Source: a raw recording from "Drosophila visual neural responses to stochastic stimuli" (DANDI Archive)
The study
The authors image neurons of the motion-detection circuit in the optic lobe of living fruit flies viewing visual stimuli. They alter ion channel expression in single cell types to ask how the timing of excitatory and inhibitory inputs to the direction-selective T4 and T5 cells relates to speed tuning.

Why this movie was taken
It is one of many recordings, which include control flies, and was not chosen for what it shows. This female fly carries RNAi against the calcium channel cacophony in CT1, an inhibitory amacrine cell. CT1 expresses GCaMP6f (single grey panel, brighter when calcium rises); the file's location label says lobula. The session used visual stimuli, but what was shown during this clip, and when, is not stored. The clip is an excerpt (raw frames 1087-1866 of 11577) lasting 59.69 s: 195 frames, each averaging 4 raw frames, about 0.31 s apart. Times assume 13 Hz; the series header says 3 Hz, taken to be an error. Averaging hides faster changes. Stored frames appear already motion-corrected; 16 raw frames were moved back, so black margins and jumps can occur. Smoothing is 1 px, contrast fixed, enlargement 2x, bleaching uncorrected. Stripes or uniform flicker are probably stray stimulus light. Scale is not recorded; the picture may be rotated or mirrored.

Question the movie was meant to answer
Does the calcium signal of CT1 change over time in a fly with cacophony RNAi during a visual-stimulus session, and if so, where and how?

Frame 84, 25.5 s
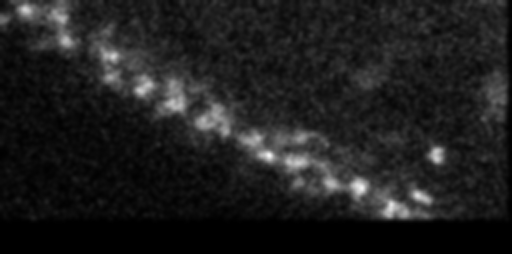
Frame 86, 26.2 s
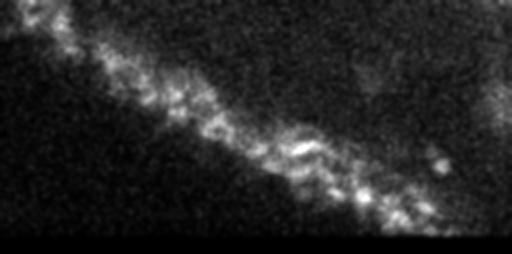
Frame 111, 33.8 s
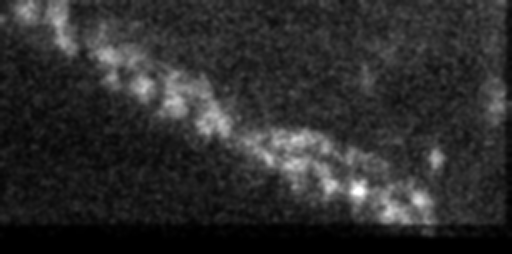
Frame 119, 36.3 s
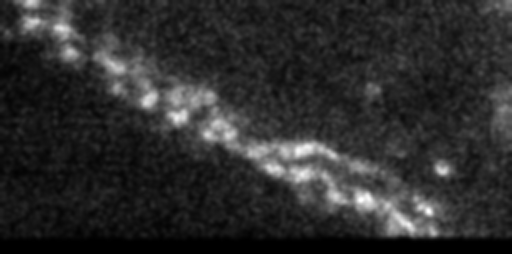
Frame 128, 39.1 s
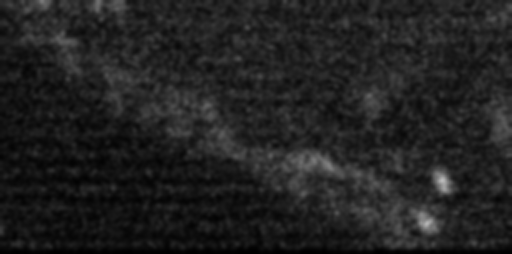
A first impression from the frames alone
A slow rise lasting about 12 s, large in the arc and weak in the boutons, starts before the stray light. Seen: the arc nearly doubles within one frame at 25.8 s, reaches about 3.5 times its opening level by 28.6-30.2 s, and stays about twice that level until 37.8 s. The boutons run mostly only 10-30% higher. At 27.1 s the arc is at its fixed brightness limit while the boutons are crisp and the isolated spot is compact and normal, so a general gain or focus change does not explain it easily. Tissue at similar sideways positions before 25.5 s and after 41.5 s shows a dim arc. The rise begins more than 2 s before stray light steps up at 28.3 s. Known: in other work CT1 terminals act almost as separate units, so a shared event lasting seconds and dominated by a process is not the expected column-by-column visual response. Inference: a calcium event in a thicker CT1 branch or in another labelled cell, perhaps linked to behavioural state. A depth change remains the main doubt.

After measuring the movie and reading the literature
One nerve branch lights up for twelve seconds
Once, in one fly out of six, a thin branch beside a row of visual-system nerve endings became about three times brighter over roughly 12 seconds while the endings brightened only about a third; gain and stray light do not explain it, and a change of focus is unlikely but not ruled out.

What could not be tested comes first: there is no z-stack, no calcium-insensitive marker, no stimulus or behaviour log, and no way to identify the cell. This is one event in one fly out of six clips.

CT1 is an inhibitory cell whose many terminals are reported to respond locally (PMC8371135). In this cacophony-RNAi fly a row of terminals is bordered on one side by a thin arc and fringe. For 25 s all parts are steady to within about 8%. At frame 85 the arc jumps from 0.97 to 1.70 times baseline in one 0.31 s frame, nears 2.9 within about a second and peaks near 3.1; the right fringe reaches about 4. Boutons rise only to about 1.3 and an isolated spot stays at 1.0. The arc is above every one of 137 quiet frames in 32 of 32 event frames, the spot in none. Onset is simultaneous along about 270 px. The arc dips near 33 s, partly in blurred frames, recovers to 2.3 by 37.5 s, and is near baseline when focus returns at about 40 s. It is a two-phase event, and clipping makes the peaks underestimates.

Focus is the serious doubt, since the brain shifts from frame 79. Frames at the same displacement just before have a dim arc (1.04-1.08), and later ones stay at or below 1.25. Frames matched on bouton and spot image differ in arc brightness by a median of 2.49-fold; late moving frames give 0.94, maximum 1.10. A brightness-free model misses the event by a median of 0.70 log units against a quiet sd of 0.05. Against my reading, only 12 of 32 event frames have a bouton image inside the quiet range; those 12 still exceed prediction by at least 0.34. A depth visited only then remains possible, about 15%. Averaging four raw frames can blur or double structures but not make crisp frames three times brighter. Stray light steps up only at frames 92-93 and stays on after the arc fades.

I infer calcium (about 78%). Owner and trigger are open: a CT1 neurite or an off-target cell. Movement precedes the event by 1.8 s, but larger later movement brings none. Boutons far from the fringe also gain about 30%, so a weak shared rise or diffuse glow accompanies it.

None of five other one-minute clips shows it. Patches in rec_15982336 are a focal shift; a small dim patch in control rec_15983160 is unresolved. Nothing ties the event to the RNAi.

The record does not mention it; the source paper could not be opened. Walking-linked aminergic activity in the optic lobe is known (PMC10168698), a plausible ordinary source. The next test is the full recording with its stimulus log, and a red structural marker.

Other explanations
1. Depth change bringing a bright process into the plane, about 15%. For: the brain moves from frame 79; 20 of 32 event frames have bouton images outside the quiet range; late arc values correlate with displacement (0.56). Against: matched-displacement and matched-image frames stay dim, the 12 in-range frames still exceed prediction, spot unchanged. A z position visited only then is not excluded.
2. Gain, laser or stray light, under 2%. Against: spot 1.00, dark corner flat until frame 92, change localised.
3. Averaging, motion correction or excerpting, about 2%. Averaging four raw frames blurs and can double structures, but cannot create a threefold gain in crisp frames (89, 94, 98); moving raw frames shifts pixels, not brightness. The excerpt hides any repeats.
4. Stimulus as trigger, about 25%. For: stimuli ran; light steps up 2.3 s after onset. Against: light stays on while the arc returns to baseline. No log, so a screen change at 25.5 s is possible.
5. Movement- or arousal-linked activity of CT1 or of an off-target modulatory cell as trigger, about 40%. For: timing after frame 79; aminergic optic-lobe activity with walking is known (PMC10168698). Against: later movement without event; no behaviour recorded.
6. Damage, or effect of the RNAi, about 10%. For: single event in a manipulated fly. Against: full recovery; not in three other RNAi clips.
Triggers 4-6 are compatible with the best explanation.

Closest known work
PMC8371135 (passages read), the nearest opened: GCaMP6f in CT1 lobula layer 1 terminals, spatially confined OFF responses about 5 degrees wide; cites strong compartmentalisation. Same cell, layer and sensor; differs in being stimulus-driven terminal responses, with no long event in a process in the passages read. Its octopamine-agonist experiments concern Tm9. What is left as new: one seconds-long event concentrated in a process beside the terminals, owner unknown.
PMC10168698 (passages read): octopaminergic, dopaminergic and serotonergic activity, including optic-lobe regions, correlates with walking; one octopamine optic-lobe component strongly. Same kind of slow state signal, other cell classes, no CT1 in the passages read.
PMC13643278 (passages read): calls CT1 large and compartmentalised and suggests channels could isolate compartments; no CT1 calcium event there.
PMC13211874 (passages read): mentions CT1 inhibition and cites Meier & Borst 2019.
Meier & Borst 2019, extreme compartmentalization in CT1: not opened, seen as a citation.
PMC7541083 (searched for CT1/optic lobe, no match; opening seen): localised activity in the APL interneuron, an analogy only.
PMC9884108 (opening only): spatially restricted activity in antennal-lobe interneurons.

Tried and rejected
Focus: tested by displacement, matched frames and two prediction models; each leaves the event unexplained, but 20 of 32 event frames lie outside the range those models know, so it is reduced, not eliminated. Gain and stray light: rejected by spot and onset order. Bleed from fringe into boutons: not supported, gain flat with distance. Spreading wave: not resolved. Movement as sufficient cause: rejected, larger later movement has no event. Similar event in other2: rejected, focal shift. Patch in other4 control: followed up, small and unresolved, no arc.

